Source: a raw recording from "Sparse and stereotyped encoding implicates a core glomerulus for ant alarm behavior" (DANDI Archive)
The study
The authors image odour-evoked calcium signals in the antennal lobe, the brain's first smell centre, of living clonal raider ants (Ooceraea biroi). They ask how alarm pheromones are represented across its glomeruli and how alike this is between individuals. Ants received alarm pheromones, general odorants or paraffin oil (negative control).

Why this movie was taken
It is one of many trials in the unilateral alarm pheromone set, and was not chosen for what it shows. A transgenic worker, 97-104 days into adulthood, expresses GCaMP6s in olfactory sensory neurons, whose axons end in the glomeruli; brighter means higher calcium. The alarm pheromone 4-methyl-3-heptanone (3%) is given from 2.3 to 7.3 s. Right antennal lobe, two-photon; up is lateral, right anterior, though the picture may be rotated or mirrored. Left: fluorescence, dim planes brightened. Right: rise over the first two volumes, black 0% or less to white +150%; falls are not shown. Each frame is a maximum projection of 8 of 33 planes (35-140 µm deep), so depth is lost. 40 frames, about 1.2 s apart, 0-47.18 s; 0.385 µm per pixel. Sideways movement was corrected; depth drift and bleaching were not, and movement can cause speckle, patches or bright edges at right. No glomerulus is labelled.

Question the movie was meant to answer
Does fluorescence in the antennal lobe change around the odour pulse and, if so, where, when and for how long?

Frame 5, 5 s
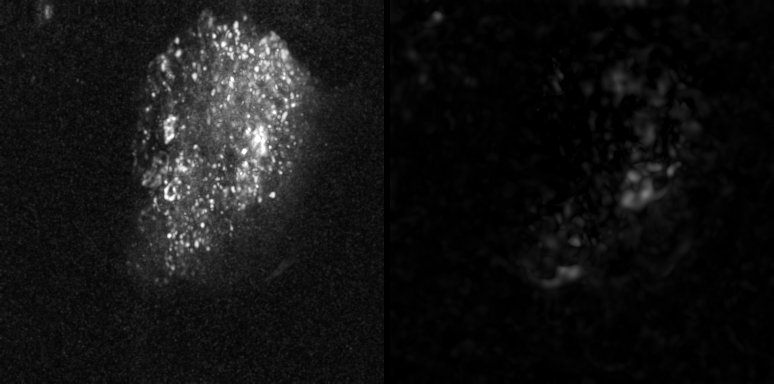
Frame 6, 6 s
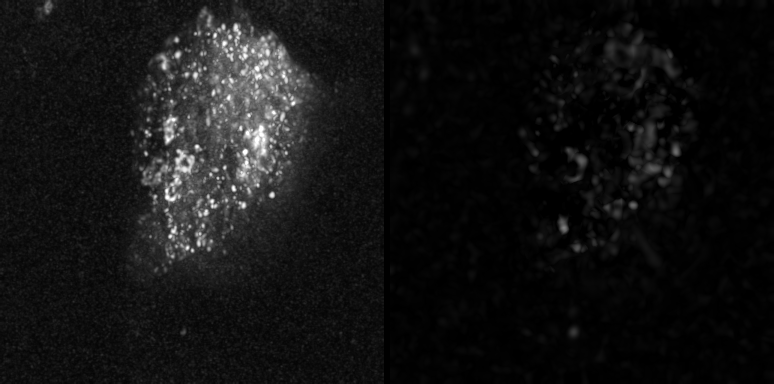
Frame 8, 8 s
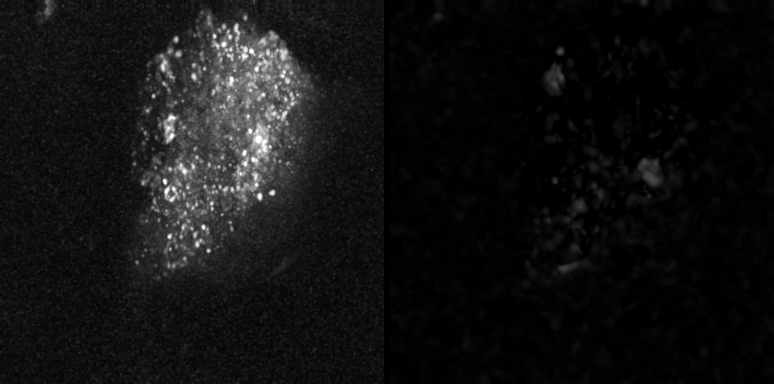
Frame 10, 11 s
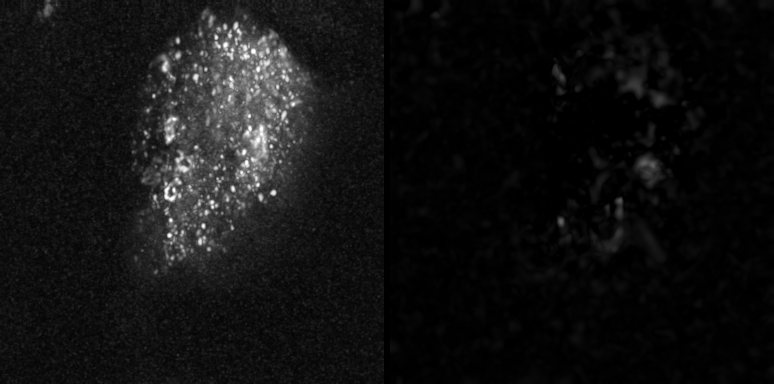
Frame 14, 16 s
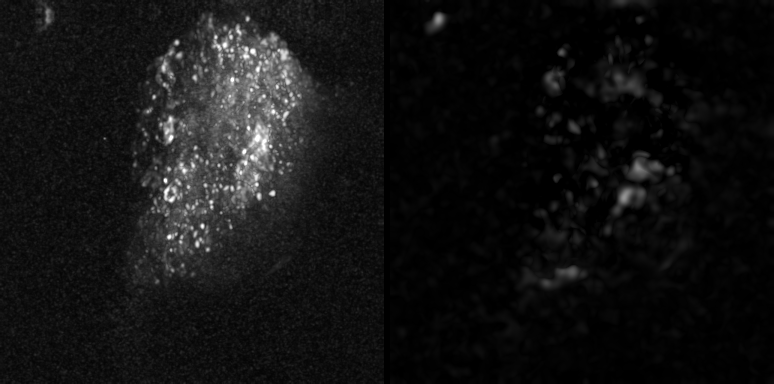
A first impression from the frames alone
One glomerulus-sized patch starts during the pheromone pulse and outlasts it by about 8 s. Seen: a patch about 9 µm across emerges during the pulse, is compact at 8-10 s, and is still raised at 13-16 s when most of the map is dark. It keeps its place while other structures come and go. Inference: it is probably a sparse 4-methyl-3-heptanone response that holds a plateau instead of adapting. Lingering odour, slow receptor deactivation or slow calcium clearance could prolong it. A lasting response could suit an alarm state, but this trial cannot show that.

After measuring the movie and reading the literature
One smell-centre spot outlasts the alarm odour
In one recording of a living ant, one glomerulus-sized spot in the brain's smell centre brightens during a 5-second puff of alarm pheromone and stays bright for about 8 more seconds; a spot lies close to the same place in two other trials of the same ant, but no odour-free control was available.

The decisive control is missing: no paraffin trial, single-plane data or odour-clearance record was available. What follows is one ant, three trials, plus three movies of other subject ids.

The first reader saw a small patch that lit up during the alarm-pheromone pulse and outlived it. The pixels agree. A 9 µm spot, plausibly one glomerulus (inference), is the most persistently raised place in the lobe: its lowest value over frames 7-14 is 27%, against 5.5% for the next separate place. Relative to its surroundings it is near zero before odour, stands out from 5-6 s, holds 22-32% until 15.7 s, and then falls as the whole lobe changes at 17 s. Two corrections: at 5 s the brightest spot lay about 9 µm away, and a faint blob was present before odour.

Is it movement? The movie is a maximum projection of sparse planes, so a depth shift could make such a patch. For movement: patch height correlates with lobe-wide similarity during the plateau (r -0.64, 8 frames), and equally persistent patches occur in later windows. Against: no link to local similarity, and nine matched late frames show no patch. In 2 of 2 further trials of this ant the strongest spot lies within 4 µm of the same place. That supports an odour response, with limits: the 48% trial aligns weakly and changes broadly at odour time, and in later windows 1 of 6 comparisons coincided as well. I put an odour-evoked response at about 80%.

The duration is seen; its cause is not. Top spots fell to half height at 18-24 s in 5 of 5 heptanone trials, though they were chosen for persistence; 12 of 32 early discs fell by 11 s, some probably through motion. A lasting trace is therefore not shown to be special to this glomerulus, and residual odour is at least as likely as slow sensory deactivation. The suggested link to an alarm state is untested.

In print, the source paper could not be opened. The nearest paper opened, a follow-up from the same laboratory, describes sparse heptanone responses and, by its captions and Methods, plots time series including earlier 90-day-old ants and integrates frames 6-40. In Camponotus, projection-neuron responses commonly return slowly over seconds and some have a prolonged tonic component. What remains is one further example at low concentration, perhaps already within the source figures.

The finding is probably real and ordinary. Tracing the patch in its own plane after three-dimensional registration, beside this ant's paraffin trials and a photoionisation record, would decide.

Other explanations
1) Residual odour in the vial line or on the antenna prolongs a normal response. For: top spots last in 5 of 5 heptanone trials. Against: 12 of 32 early discs in those trials fell to half by 11 s, though these include motion and weaker signals. About 50% as main cause of the duration; untested.
2) Sustained receptor or terminal activity, or slow calcium clearance, in this glomerulus. For: the main compact spot left at 12-15 s in this trial. Against: other spots in other subject ids last as long. About 25%; untested.
3) Depth drift brings a bright structure into a sampled plane. For: poor similarity to baseline after f3, r -0.64 with lobe-wide similarity, shifted f5 spot, equally persistent late patches, 1 of 6 late coincidences between trials. Against: no link to local similarity, matched late frames flat, onset in the pulse in this ant's trials. About 15% as whole cause; it probably shapes f3-6 and f15 onward.
4) Air-flow or solvent response, or ongoing fluctuation. The faint pre-odour blob is for it; the heptanol trial (another subject id) lacks a strong isolated spot, weakly against. About 5%; this ant's paraffin trials would decide.

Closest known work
Nearest opened: PMC11265976 (passages). Same: species, indicator, laboratory, odour; sparse responses, time series plotted according to captions; one slow decline (3-hexanone in PGb of old ants). Differs: 48%, other ants; no heptanone plateau statement found.
PMC2841603 (passages): Camponotus fellah; most responses phasic-tonic with return to baseline several seconds after offset, some with a prolonged tonic component. Differs: projection neurons, 1 s pulses, general aliphatic odours.
PMC13733831 (tried): abstract-length text, no match.
PMC10334690 (source): not openable. PMC9941220: not opened, abstract only; behaviour and pheromone identity.
Left as new: only this patch's trace at 3% in this ant, and possibly not even that, as the source figures were not seen.

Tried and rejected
Depth shift as whole cause: matched late frames show no patch, but it is not excluded. Persistence as proof: late windows have equally persistent discs. Chance estimate by area (about 1% per trial): dropped, because the late-window control gave 1 coincidence in 6. Naming the glomerulus (PGb, G1-G4): no depth or map. Matching the two other 3% movies to each other: alignment 0.46, response-map correlation 0.30; subject ids are not given and they may be one ant. Tail after 16 s: confounded. Fast decays as proof against lingering odour: motion-prone.

